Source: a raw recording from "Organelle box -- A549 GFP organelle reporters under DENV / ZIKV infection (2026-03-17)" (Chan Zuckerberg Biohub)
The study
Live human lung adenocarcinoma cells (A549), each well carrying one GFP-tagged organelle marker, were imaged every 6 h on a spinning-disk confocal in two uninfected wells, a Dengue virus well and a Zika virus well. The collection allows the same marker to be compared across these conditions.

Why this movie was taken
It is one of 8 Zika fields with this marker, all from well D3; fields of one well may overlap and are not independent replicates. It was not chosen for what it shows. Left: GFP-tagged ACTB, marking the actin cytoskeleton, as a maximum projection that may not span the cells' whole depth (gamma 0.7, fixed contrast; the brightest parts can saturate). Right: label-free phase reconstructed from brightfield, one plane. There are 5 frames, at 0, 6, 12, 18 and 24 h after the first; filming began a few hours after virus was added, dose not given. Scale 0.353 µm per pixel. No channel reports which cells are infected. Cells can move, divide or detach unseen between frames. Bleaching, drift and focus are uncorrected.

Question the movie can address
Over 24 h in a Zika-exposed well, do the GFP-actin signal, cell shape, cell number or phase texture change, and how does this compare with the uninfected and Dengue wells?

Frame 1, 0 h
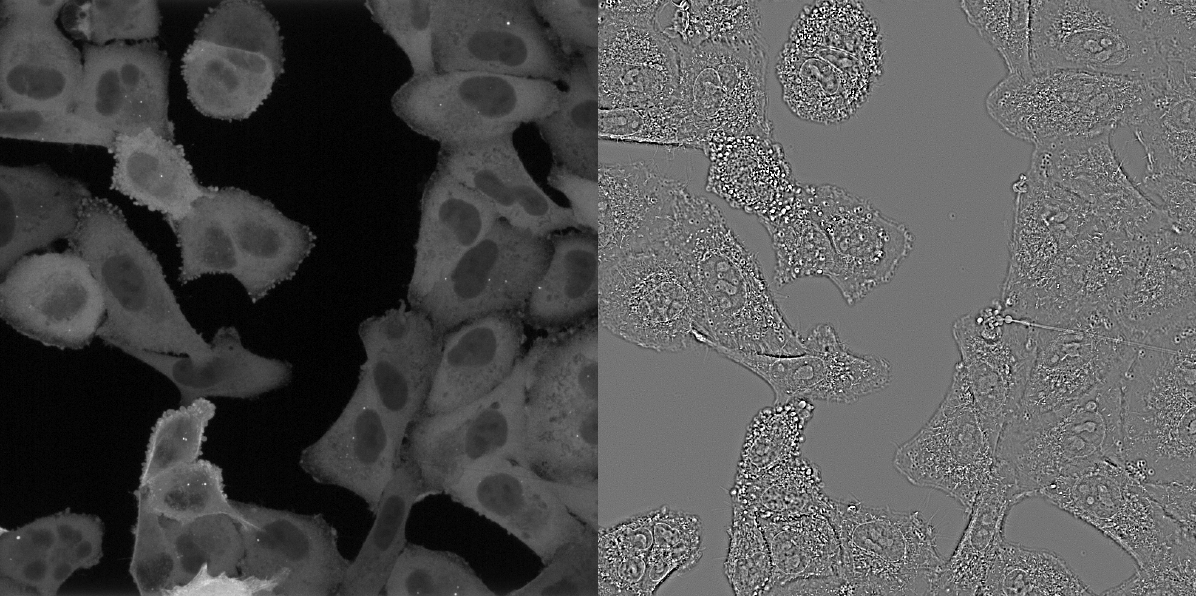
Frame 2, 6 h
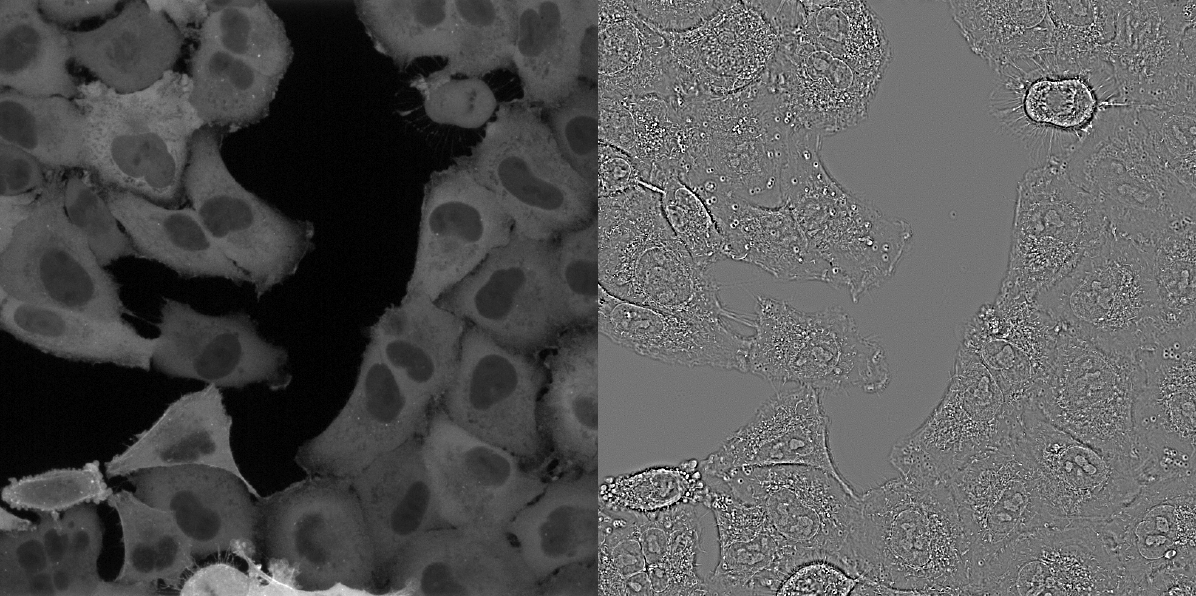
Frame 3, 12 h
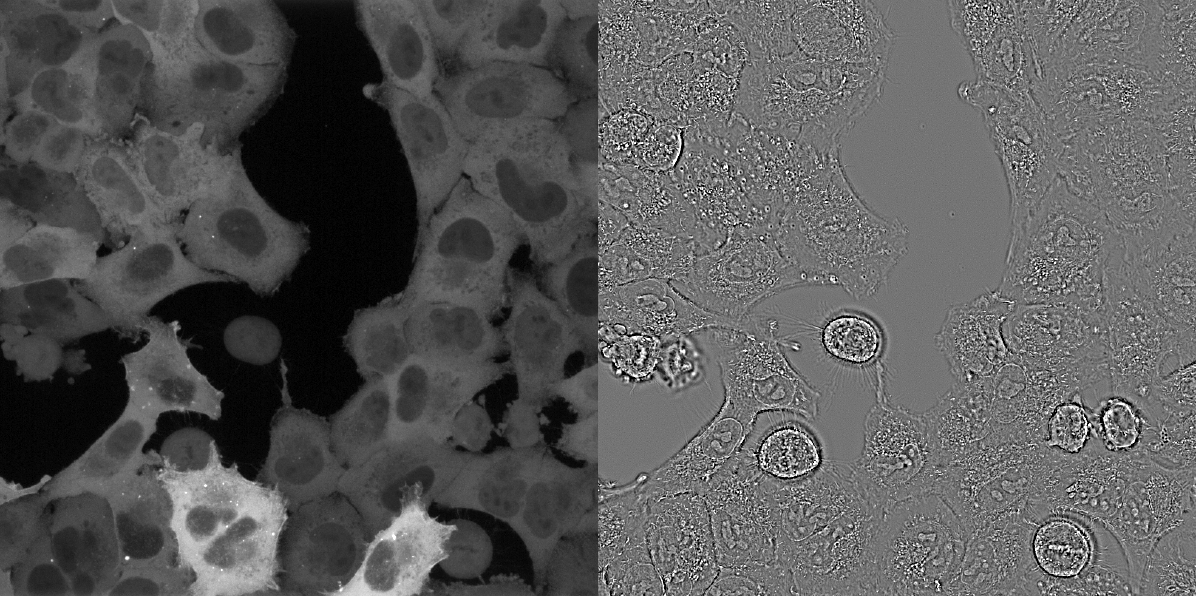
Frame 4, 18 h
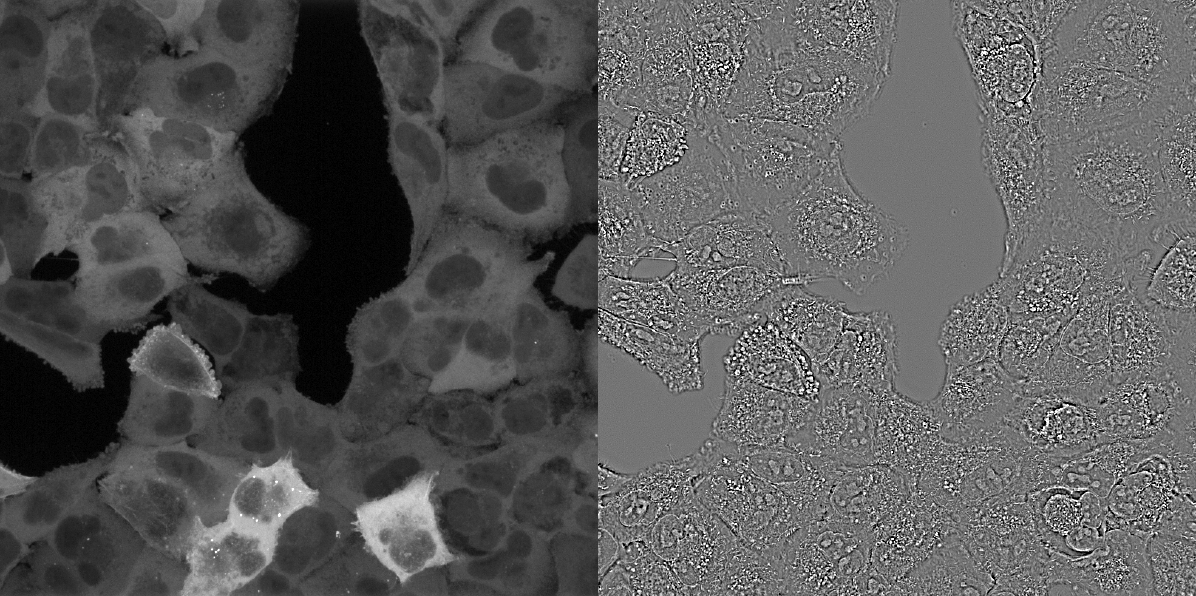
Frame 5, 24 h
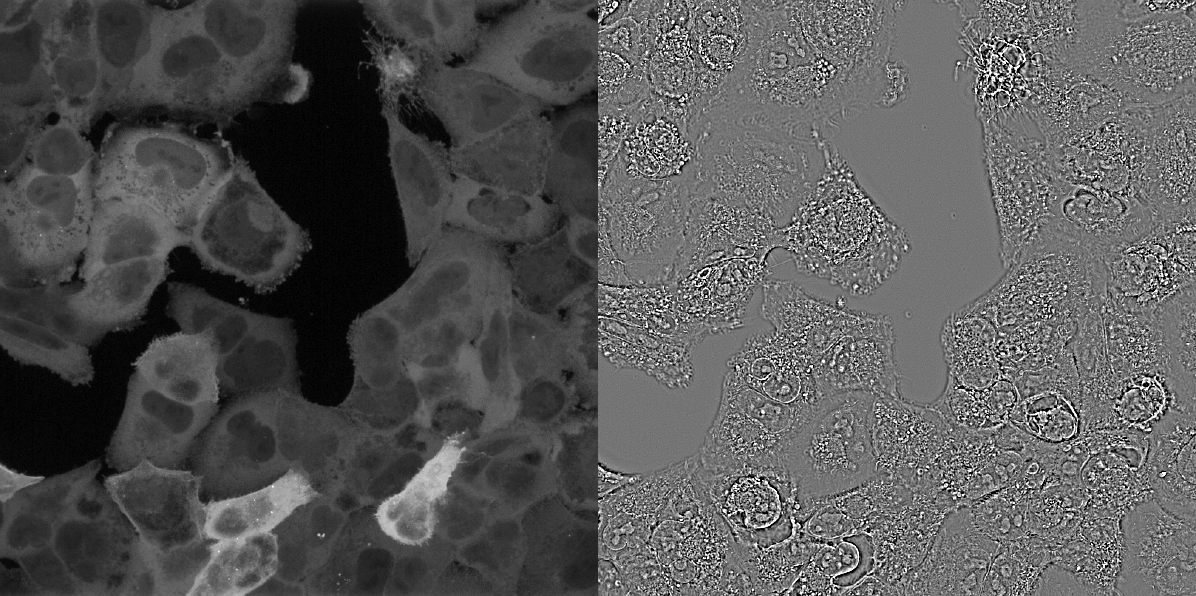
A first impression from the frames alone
A wide perinuclear zone poor in GFP-ACTB forms, with an actin-rich outer rim and one brighter patch beside the nucleus. Seen: at 18 h a granular ring blurs the nuclear outline. By 24 h GFP-ACTB around the nucleus is about half its former level, the surrounding rim stays bright and finely knobbed, and phase in the zone is densely granular. Established: Zika replicates on ER membranes and in other cells packs the central ER into dense matrices. Inference: crowded membranes or vacuoles may exclude both soluble and filamentous actin, so the dim zone could be a negative image of a replication compartment. The brighter patch could be an actin-rich spot near the centrosome or Golgi, or a fold of cytoplasm. Stress vacuolation could look the same.

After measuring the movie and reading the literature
Actin-poor zone forms around one nucleus
In one cell of a Zika-exposed well, the region around the nucleus lost more than half of its tagged-actin signal between 12 and 24 hours while a bright outer rim stayed; swollen or crowded internal membranes pushing actin aside is a likely but untested cause, and nothing shows that this cell was infected.

What cannot be tested comes first: no label shows infection, ER or death, there are no z-slices, and scoring was unblinded. What follows is one cell in one of six movies.

The change is real in the pixels. A cell at the edge of the left island goes, from 12 to 24 h, from evenly filled GFP-actin with a dark nucleus to a broad dark zone around the nucleus inside a bright, knobbed rim. After undoing the display gamma, perinuclear signal in hand-placed spots falls 195, 173, 81, while the nucleus stays at 93-98 and the outer cytoplasm ends at 170 against 176. A radial profile agrees. Uniform bleaching would not spare rim and nucleus. A maximum projection that misses part of the cortex, or local thinning, could still exaggerate or create the zone. The cell's mean signal fell 27%, but the field's median fell 17%, so net loss of actin is not shown.

Two parts of the first description change. The "brighter patch" is not a gain: at 184-187 it matches the earlier cytoplasm, and looks like cytosol kept beside or in a nuclear indentation (inference). And dense granularity does not mark the most actin-poor places. Perinuclear phase SD was 46 at both 18 and 24 h while GFP halved, and the darkest lacunae, about 36 µm², are smoother than the rest of the ring (SD 35 v 49). Fluid-filled or dilated spaces among organelles fit this better than solid packed membrane.

Does it belong to infection? The full pattern recurs in 0 of 5 other movies, two of them Zika. Looser dark, phase-smooth spaces appear in a second cell here, 1 of 2 other Zika fields, 1 of 1 Dengue field and 0 of 2 uninfected fields. Uninfected cells do show a mildly dim granular area beside the nucleus. Coarse phase texture at 24 h covers 14-20% of cell area in 3 of 3 Zika fields, 9% in one Dengue field and 1.2% in both uninfected fields; but two of three Zika fields were already higher at 0 h (10.5, 10.6, 5.4% v 3.5, 5.6%), focus affects it, and each condition is one well. It says nothing about this cell.

Best account, about 50%: stress or cytopathic membrane dilation and organelle crowding, in line with reported ZIKV vacuolation. A replication compartment's negative image (20%), non-viral stress (20%) and a depth effect (10%) remain.

No paper accompanies the record. The nearest opened paper shows ER-based perinuclear Zika compartments of similar size; another reports F-actin moving towards the nucleus. What is left as new is only this live GFP-ACTB view in one cell. Staining for ER, NS4B and double-stranded RNA with z-stacks, scored blind across wells, would decide.

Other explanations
(a) Negative image of a Zika replication compartment, about 20%. FOR: perinuclear; ring about 284 µm², inside the published 50-300 µm²; these compartments rise from 16 h after infection. AGAINST: encircles the nucleus; GFP is lowest where phase is smoothest; >80% of infected HeLa cells had such compartments at 32 h, but this pattern was in 1 cell of 3 Zika fields (infected fraction unknown); one paper reports F-actin gathering towards the nucleus.
(b) Non-viral stress or early death of one cell, about 20%. FOR: knobbed rim, a single cell, no infection label. AGAINST: 0 such cells in 2 uninfected fields, one well only.
(c) Thinning, focus or projection depth, about 10%. A maximum projection that misses the upper or lower cortex could deepen or create the apparent zone, and local thinning over a flat region could too. AGAINST: nucleus and rim keep their values in the same frame; bleaching alone would dim all parts. Not excluded without z-slices.
(d) Normal organelle-rich centre: uninfected cells show a mildly dim, granular juxtanuclear area, so the mechanism may be ordinary; the encirclement and depth were not seen there.
Patch: cytosol retained in a nuclear indentation is likeliest (inference); centrosome or Golgi actin not excluded.

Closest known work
Nearest opened: PMC10754076: ZIKV concentrates ER in perinuclear main replication compartments, 50-300 µm², from 16 h. Same: place, size, timing. Differs: ER marker in HeLa; tests actin drugs; no actin exclusion in the passages read.
PMC10766649 (opened): ZIKV draws F-actin TOWARDS the nucleus at 24 h (phalloidin; Huh7 discussed) and cites no apparent actin change in U2OS. Opposite direction; F-actin rather than total GFP-ACTB, so not a direct contradiction.
PMC8379325 (opened): ZIKV disrupts stress fibres in Sertoli cells, actin at the periphery; no perinuclear dark zone in passages read.
PMC6971992 (review, opened) and PMC7508361 (opened): ER vacuolation and paraptosis-like change; no actin negative image in passages read.
PMC11891074 (review, opened): actin rings, vimentin and microtubule cages around viral factories.
PMC12968617 (not opened; abstract): vimentin cage in DENV/ZIKV.
PMC5470047 (Monel 2017, primary vacuolation paper): not in the open collection.
Left as new: only a live view, in one cell, of a GFP-ACTB-poor perinuclear zone.

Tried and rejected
Automatic search for large enclosed dark areas: it found the target (4600 px), but areas above 4500 px also appeared in Zika 2 and 8, Dengue 0 and uninfected U1_3 (4544, 4714, 4620 px). The ones put in the gallery looked like merged nuclei, dim neighbours or juxtanuclear zones, so area alone does not separate conditions. Phase shifts up to 8 px: GFP-granularity rho positive in 14 of 15 (0.10 to 0.43), -0.12 in one extreme shift. Phase texture depends on focus and density: U1_1 had a low median SD (17.9), U1_3 28.3, Zika 33-41. Large slab-like GFP-dark, phase-clear spaces in Zika 2 were not counted as the same pattern. The two folders in the sandbox that this session had not opened were not used. Not run: blind scoring; Dengue 4, Zika 1 and the B3 uninfected well (five-movie limit); z-slices and infection label (absent).

